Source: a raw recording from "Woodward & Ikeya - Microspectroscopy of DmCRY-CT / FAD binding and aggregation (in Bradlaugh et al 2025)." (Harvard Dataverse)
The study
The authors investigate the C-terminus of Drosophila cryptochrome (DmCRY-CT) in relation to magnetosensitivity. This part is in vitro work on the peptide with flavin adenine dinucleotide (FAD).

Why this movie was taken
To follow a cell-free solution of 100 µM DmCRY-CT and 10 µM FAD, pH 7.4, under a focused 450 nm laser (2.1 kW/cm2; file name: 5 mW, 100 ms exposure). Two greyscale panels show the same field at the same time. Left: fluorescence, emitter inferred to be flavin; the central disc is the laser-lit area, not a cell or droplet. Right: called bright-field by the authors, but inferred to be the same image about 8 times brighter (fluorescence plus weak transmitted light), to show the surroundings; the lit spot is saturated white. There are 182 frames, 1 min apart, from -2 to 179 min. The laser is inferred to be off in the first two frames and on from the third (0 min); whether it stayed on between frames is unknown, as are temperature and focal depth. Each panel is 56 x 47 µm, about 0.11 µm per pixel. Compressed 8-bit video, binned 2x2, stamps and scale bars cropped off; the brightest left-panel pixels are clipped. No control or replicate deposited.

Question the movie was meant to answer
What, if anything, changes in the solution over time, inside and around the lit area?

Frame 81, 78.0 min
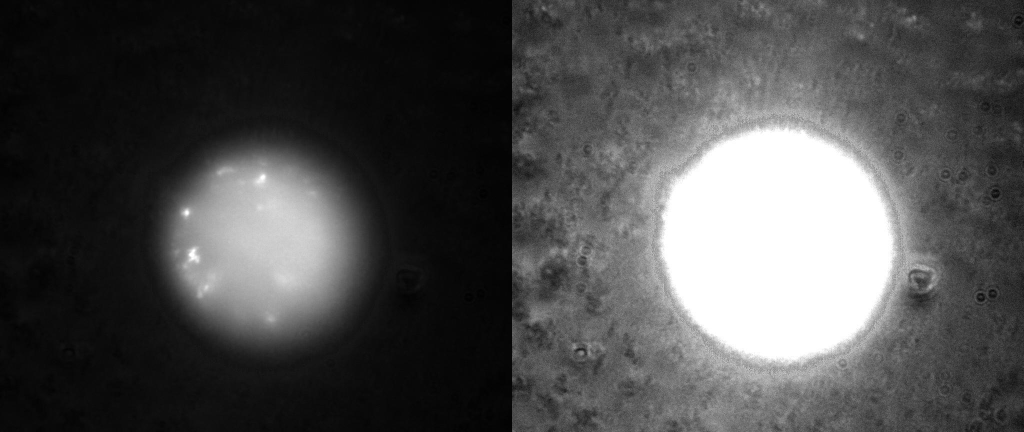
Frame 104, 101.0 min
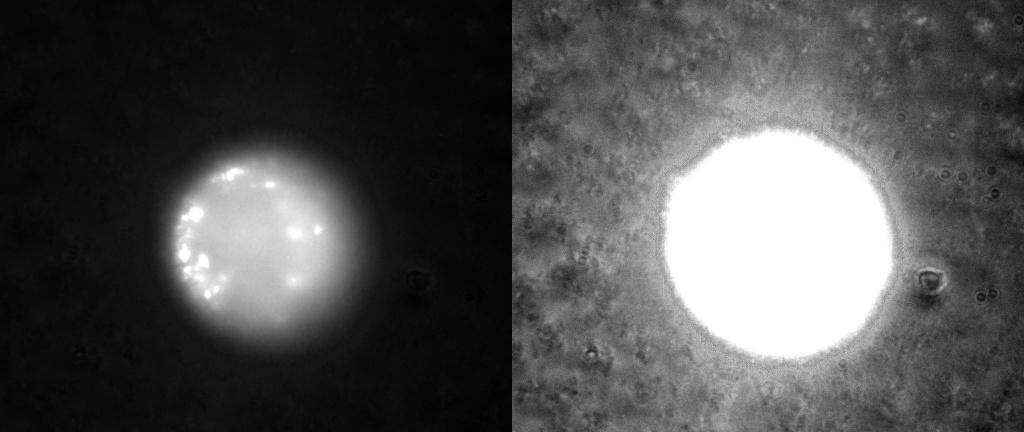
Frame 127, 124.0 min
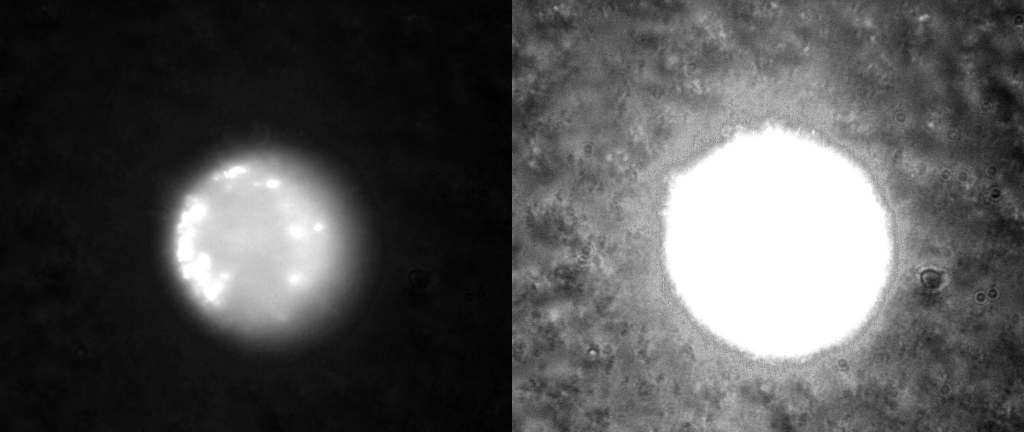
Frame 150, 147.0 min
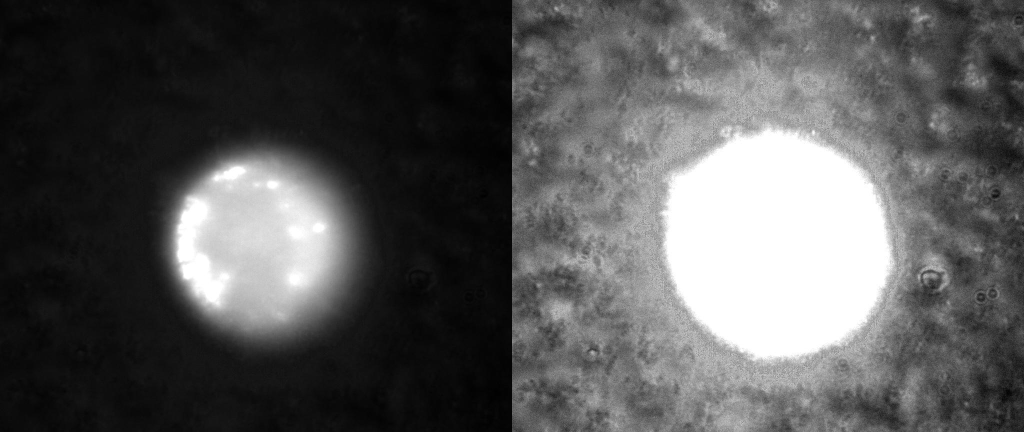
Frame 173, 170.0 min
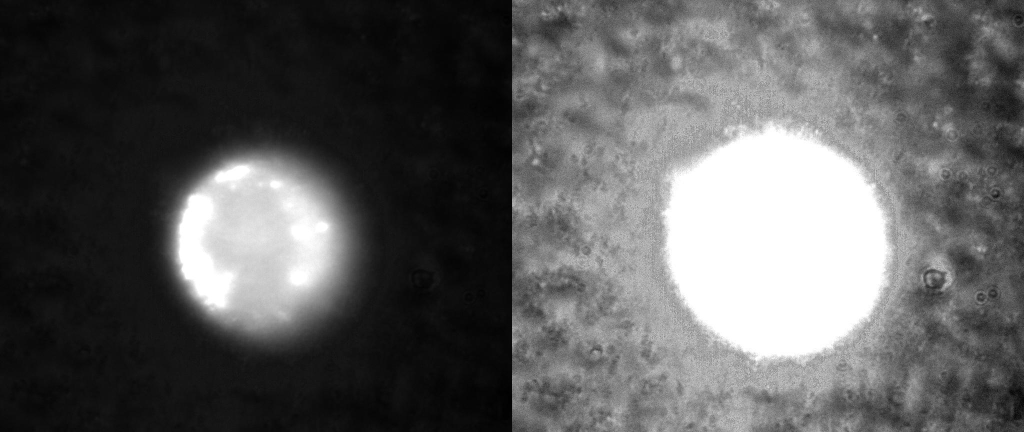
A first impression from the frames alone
Flavin-bright deposits form an incomplete ring and leave the most intensely lit centre nearly free of clumps. Seen: from about 78 min, lasting deposits gather on the side away from the shadowed body, along the upper arc, and then at partway-in sites on the shadowed body's side. The centre stays smooth to 179 min. Deposits look clipped but the central glow does not, so comparably bright clumps there should be visible. Clumps also become common outside the beam, so the lit centre is unusual in lacking them. Inference: strong light may prevent, dissolve, bleach or repel aggregates, while intermediate light permits or promotes them. This would be light-driven exclusion as well as light-driven assembly. Alternatives are chance placement of a few clumps, rim material carried in by sample drift, or clumps in the centre whose flavin has bleached to match the glow. Bulk heating is a weak candidate because dilute FAD in a thin layer absorbs little of a few mW, although deposits or glass could absorb more.

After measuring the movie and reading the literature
Bright clumps ring a clearer laser-spot centre
In one recording of a fly cryptochrome fragment mixed with FAD, glowing clumps built up as a broken ring in a blue laser spot and few stayed in its brightest part, but one that landed there survived to the end, so strong light does not simply forbid or dissolve clumps.

The tests that would decide the cause (other spots and powers, moving the beam, a late laser-off image) do not exist in this deposit. What follows describes one spot in one movie.

When a mixture of a cryptochrome tail peptide and FAD was lit with intense blue light, glowing clumps built up over three hours. The first reader saw an incomplete ring with a clear middle and suggested that strong light excludes clumps. The pattern is there. In the frames measured, no clipped pixel lies within 2.2 um of the disc centroid while thousands gather farther out, and a smooth zone of about 4 um radius lasts to the end. Clipping does not hide bright central clumps: artificial spots 15 grey levels above the glow were found over 90% of the time.

Is the middle emptier than chance allows? Of 23 lasting clumps first seen by frame 85, 3 began at 70% or more of peak light, where 9.5 were expected by area (P=0.004). But most clumps lie on the left, which holds little of the brightest area. Split by side, the left has 0 of 13 (2.8 expected, P=0.04) and the rest 3 of 10 (4.9 expected, P=0.20), weaker still at stricter thresholds. Deposits outside the beam also rose first on the left. A shortage is therefore suggestive, and confounded with side.

Strict exclusion is contradicted by 1 of the 23: a clump first seen at 80 min, 1.2 um from the fluorescence maximum at about 99% of peak, which remained for the rest of the film. The empty patch also sits about 12 pixels to one side of that maximum. Aggregates arrive formed and then move with the drifting sample, so uneven capture is my preferred account.

Something milder may add to it. In a sector with few clumps, the late gain was 1.26 at the brightest light and 1.63 at 70-85% of peak. The near-centre clump did not brighten while two others did. Slower growth or bleached flavin would fit. So would an optical change, since the disc's edge sharpened. The brief stay of central specks is not evidence, because specks midway out were as brief. Dim or bleached clumps could be hidden in the centre, whose fine texture is no lower than outside.

The record reports more and larger particles under light but no ring or clear centre; the preprint was not read. The nearest paper opened describes laser-trapped apoferritin growing outward from the focus. A cleared middle in a flavin-peptide deposit was not found in print, but it remains a lead, not a result.

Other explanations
1. Strict light-driven exclusion (prevention, dissolution, repulsion): about 8%. For: pooled deficit. Against: clump A survives at about 99% of peak for 99 min; empty patch off-centre from the fluorescence maximum.
2. Reduced retention, slower growth or bleaching at high light, without exclusion: about 25%. For: pooled deficit; smooth gain highest at intermediate light; clump A went 42 to 39 levels in frames 84-98 while B (0.87 of peak) went 37 to 43, and a third went 55 to 72 between frames 90 and 98. Against: side-split deficit weak; three clumps only, differing in sharpness; clipping.
3. Bleached or non-fluorescent clumps hidden in the centre: not excluded, overlaps with 2; scattered ring light could also make that texture.
4. Optical change: the disc edge sharpens, with gain falling to 0.69 at the dim rim in the lower-right sector, as if light came more from a thin layer. Could produce the smooth gain pattern, not the discrete clumps. About 20% as a contributor.
5. Sample drift making the ring: under 5%. Drift of about 2 um moved A outward and left clumps inward together.
6. Clipping hiding bright central clumps: excluded (centre mean 224 or less; injections recovered).
7. Heating or thermophoresis: untestable, temperature unknown.

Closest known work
Nearest opened: PMC12569677 (passages). Laser-trapped apoferritin condenses at the focus and spreads outward over about 75 min. Same: local laser-driven protein assembly over an hour or so. Differs: trapping forces, growth from the focus. Left as new here: an incomplete ring with few lasting bright clumps in the middle, in a flavin-peptide solution, in one movie.
- PMC13335755 (passages): focused laser gathers tubulin at and around the focus, partly by heat; no cleared centre in passages read.
- PMC3338543 (passages): blue-laser photobleaching fixes fluorescein-tagged molecules to glass, with intensity setting the amount; nearest for light-driven surface capture; no central clearing in passages read.
- PMC9977682 (passages): same research line; DmCRY-CT and FAD in fly neurons; peptide deposition not described in passages read.
- PMC9448785 (abstract in search only): light expels ions in perovskite to form a bright ring; only the geometry is alike.

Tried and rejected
- Late radial spot counts: inverted-image detections become common beside bright clumps from frame 71; lasting clumps were counted instead, by first frame up to 85.
- Stuck/arrival ratios by light (for example 20 of 118 against 3 of 201): not used as sticking rates, because an absolute threshold shows dimmer specks in brighter light, which inflates the bright-light denominator.
- One-frame lifetime of central specks as evidence for the centre: specks at 45-60 px are equally short-lived.
- Backward peak tracking hops at low contrast; replaced by drift-guided search and viewing.
- Fixed dots for drift: they are optics dust.
- High-pass moat round a central island: filter effect.
- Right panel as an independent view: it is the left times about 7.8 (r=0.98), saturated in the spot.
- Duplicate frames: none.
Could the raw data handling produce it? 8-bit clipping enlarges and merges ring clumps and stops growth measurement; compression and binning may hide faint central clumps; averaging was used only for gain, zone and texture maps. The discrete ring and clump A are visible in single frames.

